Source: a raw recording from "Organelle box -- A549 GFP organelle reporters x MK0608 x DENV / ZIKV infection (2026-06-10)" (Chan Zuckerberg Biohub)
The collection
Live A549 human lung adenocarcinoma cells carrying one GFP organelle marker and one mCherry virus reporter were imaged with or without dengue or Zika virus, and with MK-0608 (blocks viral genome replication) or its solvent DMSO. This marker's set covers uninfected and Zika-infected wells, each with DMSO or 30 µM MK-0608.

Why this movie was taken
It is one field of the uninfected, DMSO (vehicle) condition, a control. Top left: GFP-SEC61B (endoplasmic reticulum), a maximum projection that may not span the cells' whole depth. Top right: label-free phase, one plane. Bottom left: mCherry pAL17, a ZIKV translocation sensor; from general knowledge, such sensors are anchored in the ER and move into the nucleus once cut by the viral protease. Bottom right: merge, GFP green, mCherry magenta. Four frames, at 0, 6, 12 and 18 h after the first; cells can move, divide or detach unseen between them. 0.352 µm per pixel. Fluorescence is shown at gamma 0.7 with fixed contrast; the brightest parts can saturate. No correction for bleaching, drift or focus. Fields of one well may overlap and are not independent replicates.

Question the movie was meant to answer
Without virus or antiviral, how do the ER marker, the sensor's distribution and the cells look over 18 h, and does anything change?

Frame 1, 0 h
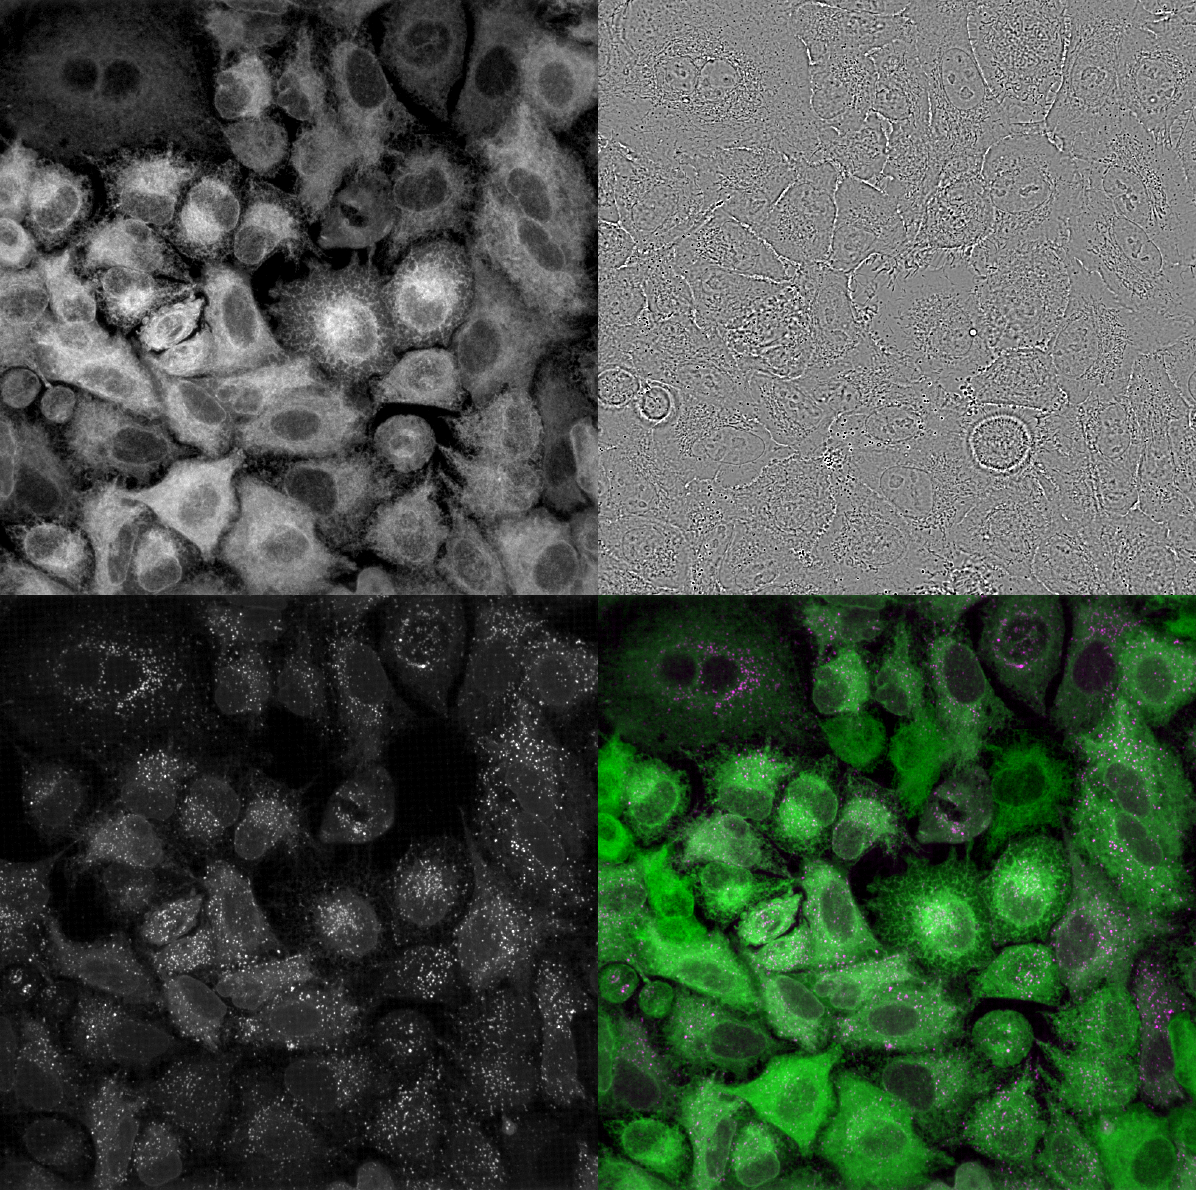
These A549 lung carcinoma cells carry two reporters tied to the endoplasmic reticulum. GFP-SEC61B, the tail-anchored beta subunit of the SEC61 translocon, marks the membrane network where secretory and membrane proteins enter the ER, which is continuous with the nuclear envelope. The pAL17 sensor, by the general design of such reporters (PMC9640912), stays ER-anchored until the Zika protease frees its mCherry to enter the nucleus. Flaviviruses also remodel the ER into replication compartments, so these uninfected, vehicle-treated cells show how much ER and sensor variation arises without virus.

At the start, most cells have an intact ER: SEC61B rims the nuclei, is dense beside them and thins into a lacy peripheral network in well-spread cells. SEC61B level varies widely, and a very large binucleate cell is among the dimmest. One compact pair already looks abnormal, with condensed, folded ER under coarse, strongly refracting granules, so these cells are probably stressed. The sensor gives a faint diffuse signal about as strong over nuclei as around them, some nuclear rims and many puncta, often juxtanuclear; no nucleus is selectively filled. The puncta are probably mCherry persisting in lysosomes, where red fluorescent proteins cut from their partners can accumulate (PMC10085801), though sensor aggregates are possible. Some SEC61B-positive cells have almost no sensor and could not report cleavage.

The population is proliferating. Two small round cells with halos, joined at a thin bridge, are probably sisters finishing cytokinesis. A dim cell whose dark central slit excludes both reporters is probably in metaphase, with its chromosome plate seen edge-on. A larger round, haloed cell may be entering mitosis or be loosely attached.

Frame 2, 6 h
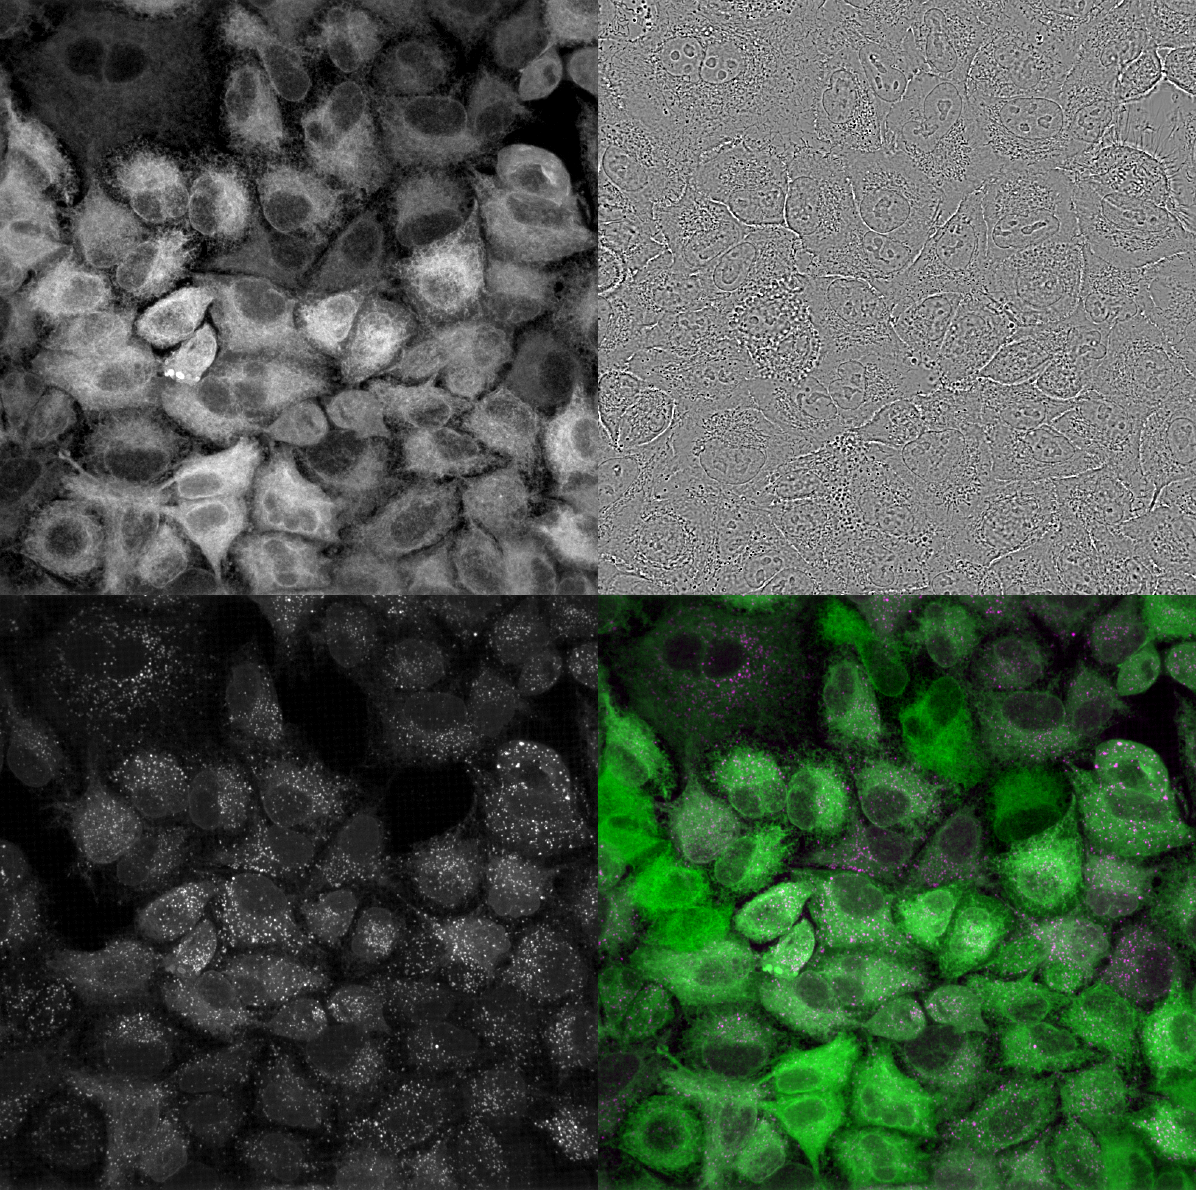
The monolayer keeps dividing and rearranging while its ER organisation holds, as expected without virus. The dim cell with the slit-like, reporter-free core at 0 h has given way to two dim interphase cells with similarly low SEC61B, which supports reading it as metaphase. Likewise a star-shaped, strongly SEC61B-positive cell and an angular one have each been replaced by two adjoining cells of similar reporter level, probably daughters that inherited the ER and rebuilt nuclear rims. The bridged round sisters have flattened into two touching cells. The larger round, haloed cell is gone; two adjoining flat cells with matching SEC61B and low sensor lie near its place and could be its daughters, whereas two small rounded cells further off carry at least twice its sensor and fit less well. Division itself fell between frames, so migration may contribute.

SEC61B still forms nuclear rims, juxtanuclear sheets and peripheral lace, and the giant cell remains dim and binucleate. In the compact pair that was already granular at 0 h, one cell has gained several very bright SEC61B globules at its edge, with only weak sensor in them. Because this pair was abnormal beforehand, blebs of a stressed cell are a likely reading; stacked ER membranes or overexpression aggregates remain possible. Such bodies can therefore arise without infection.

The sensor remains mostly punctate over a faint diffuse signal, with no clear shift into nuclei, and some cells still lack it, as expected without viral protease.

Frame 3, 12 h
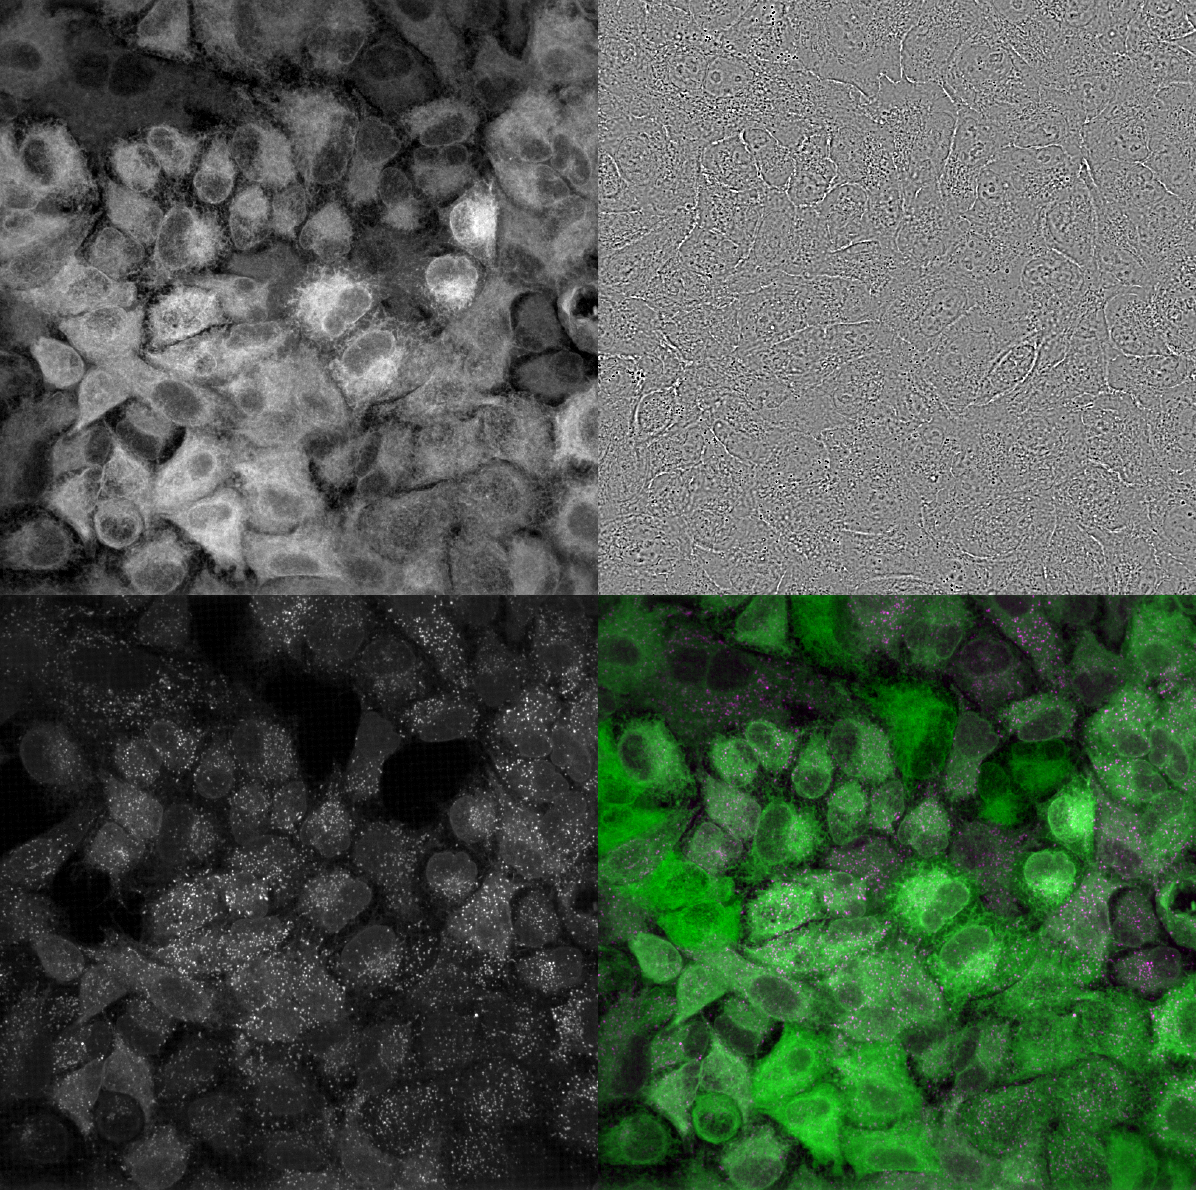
Cell division is probably what reshaped this monolayer, and the daughters have rebuilt a normal ER. The sensor-negative, SEC61B-positive cell on the right of the group now has two smaller sensor-negative cells in its place. That missing sensor works as a lineage tag, supporting division over chance arrival. Nearby, one strongly SEC61B-positive cell has likewise been replaced by two, and the cluster below the giant cell contains more, smaller cells. The divisions themselves fell between frames, so migration may contribute.

SEC61B still draws nuclear rims, dense juxtanuclear ER and peripheral lace. The giant cell stays dim and binucleate. The bright globules seen at 6 h are no longer evident, and the coarse granules over the compact pair have gone too. A flatter, sensor-rich cell with mottled ER lies there now, so the stressed cells may have respread, or been lost and replaced. At the margin, a SEC61B-bright cell now surrounds a large dark cavity that also lacks sensor, possibly a vacuole or a stressed cell.

The sensor remains punctate with faint diffuse signal, and nuclei do not fill, so division and crowding have not mimicked protease cleavage here. In a Zika-infected field of the same set, many nuclei are brightly filled at this time point and SEC61B is gathered into dense juxtanuclear masses, neither of which these cells show.

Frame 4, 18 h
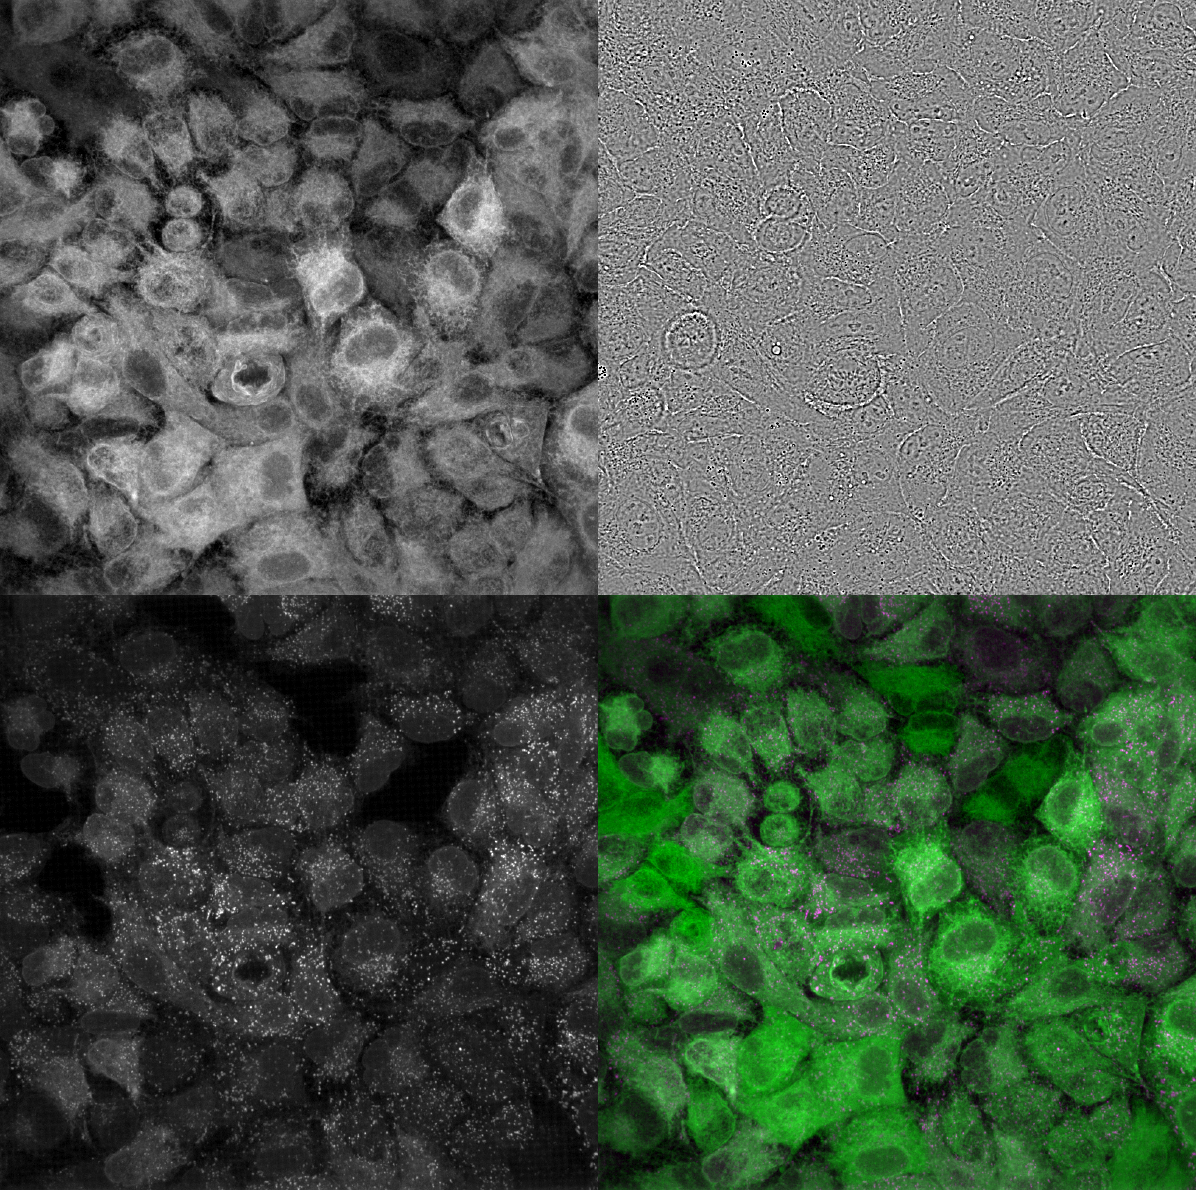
Cells are again caught in or just after division, further support for the proliferation inferred earlier. By an eye count the field now holds nearly 90 nuclei, against about 60 at the start. Two small, round, touching SEC61B-positive cells with phase halos are probably sisters finishing cytokinesis. A sensor-negative cell has also rounded up with a halo, probably in mitosis. Above, the single angular sensor-negative cell has given way to several, including a compact pair with facing nuclei, consistent with division, though overlap at 12 h could have hidden one.

A newly rounded cell near the centre has SEC61B packed around an irregular dark core that also excludes the sensor. Mitotic chromosomes and spindle exclude ER, so this may be mitosis; a vacuole or a stressed cell is equally possible. Neighbours keep nuclear rims and peripheral lace. The dim giant cell is partly replaced or covered by a brighter neighbour, so its two nuclei can no longer be confirmed.

A few coarse sensor clusters lie centrally, perhaps from lysosomal accumulation or crowding, but across the field the puncta are no larger or clearly more numerous than at the start. The diffuse sensor is still about equal over nuclei and their surroundings, as at 0 h. In a Zika-infected field of the same set at this time, bright nuclei stand several-fold above their cytoplasm. Over 18 h, ER shape varies without virus while the sensor's nuclear readout stays quiet.

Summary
GFP-SEC61B marks the ER network and nuclear envelope of these A549 cells. The pAL17 sensor should stay ER-anchored until Zika protease releases its mCherry to the nucleus. At 0 h, nuclear rims, dense juxtanuclear ER and peripheral lace were established, and the sensor was faint and diffuse, with many puncta. Probable mitosis was already visible: a bridged pair of round sisters and a cell with a slit-like core free of both reporters. From 6 to 12 h, several single cells, including that one, were replaced by pairs of cells with similar reporter levels, probably daughters that had divided between frames. A compact, granular, probably stressed pair present from 0 h bore very bright SEC61B globules at 6 h; granules and globules were gone at 12 h. By 18 h the field was more crowded, with nearly 90 nuclei against about 60 at 0 h by an eye count. Two touching, round, haloed cells were probably sisters finishing division, and a sensor-negative cell had rounded up. Another rounded cell had ER packed around a core excluding both reporters. Most cells kept ordinary ER throughout, so the ER was maintained through probable proliferation, while the sensor showed no nuclear translocation.

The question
For this field the answer is fairly clear: in all four frames, most cells kept nuclear rims and reticular ER, and the sensor stayed punctate with faint diffuse signal. That diffuse signal was about equal over nuclei and their surroundings at 0 and 18 h. A Zika-infected field of the same set, by contrast, showed many filled nuclei by 12 h, with bright nuclei several-fold above their surroundings at 18 h, lobed nuclei and dense juxtanuclear ER masses. What changed here was cell arrangement and number, the closing of gaps, and a few unusual ER shapes (condensed pair at 0 h, globules at 6 h, cavities at 12 and 18 h). Coarser sensor clusters at 18 h were local; puncta size across the field did not rise. Two other fields of this well also lacked infected-like nuclear filling, but they are not independent replicates. Six-hour gaps hide divisions, deaths and brief sensor shifts, and sensor-negative cells cannot report.

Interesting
1. Sensor-negative, SEC61B-positive cells recur in patches in every frame. They may be clones that lost or silenced the sensor and would lower apparent infection rates. I am confident they recur, moderately that they are clonal; one was replaced by a sensor-negative pair between 6 and 12 h. Frequent imaging with lineage tracking, plus sorting and PCR for the sensor gene, would test this.

2. Many sensor puncta lack matching SEC61B brightening. They may be mCherry surviving in lysosomes after ER turnover (red fluorescent proteins can be cut from their partners and accumulate there, PMC10085801), or aggregates. The mismatch is fairly clear, its cause uncertain. LysoTracker or LAMP1 staining, and blocking autophagy or lysosomal degradation, would distinguish these.

3. Cells with dark, reporter-free cavities appear at 0, 12 and 18 h. The 0 h slit was probably a metaphase plate, because two similarly dim cells took that cell's place by 6 h. The larger cavities at 12 and 18 h are less certain: mitosis, vacuoles, stress or one cell engulfing another are alternatives, and they need not share a cause. Mitosis can itself drive engulfment in some human cancer lines (PMC5505699). A live DNA dye, a membrane dye and z-stacks every few minutes would separate them.

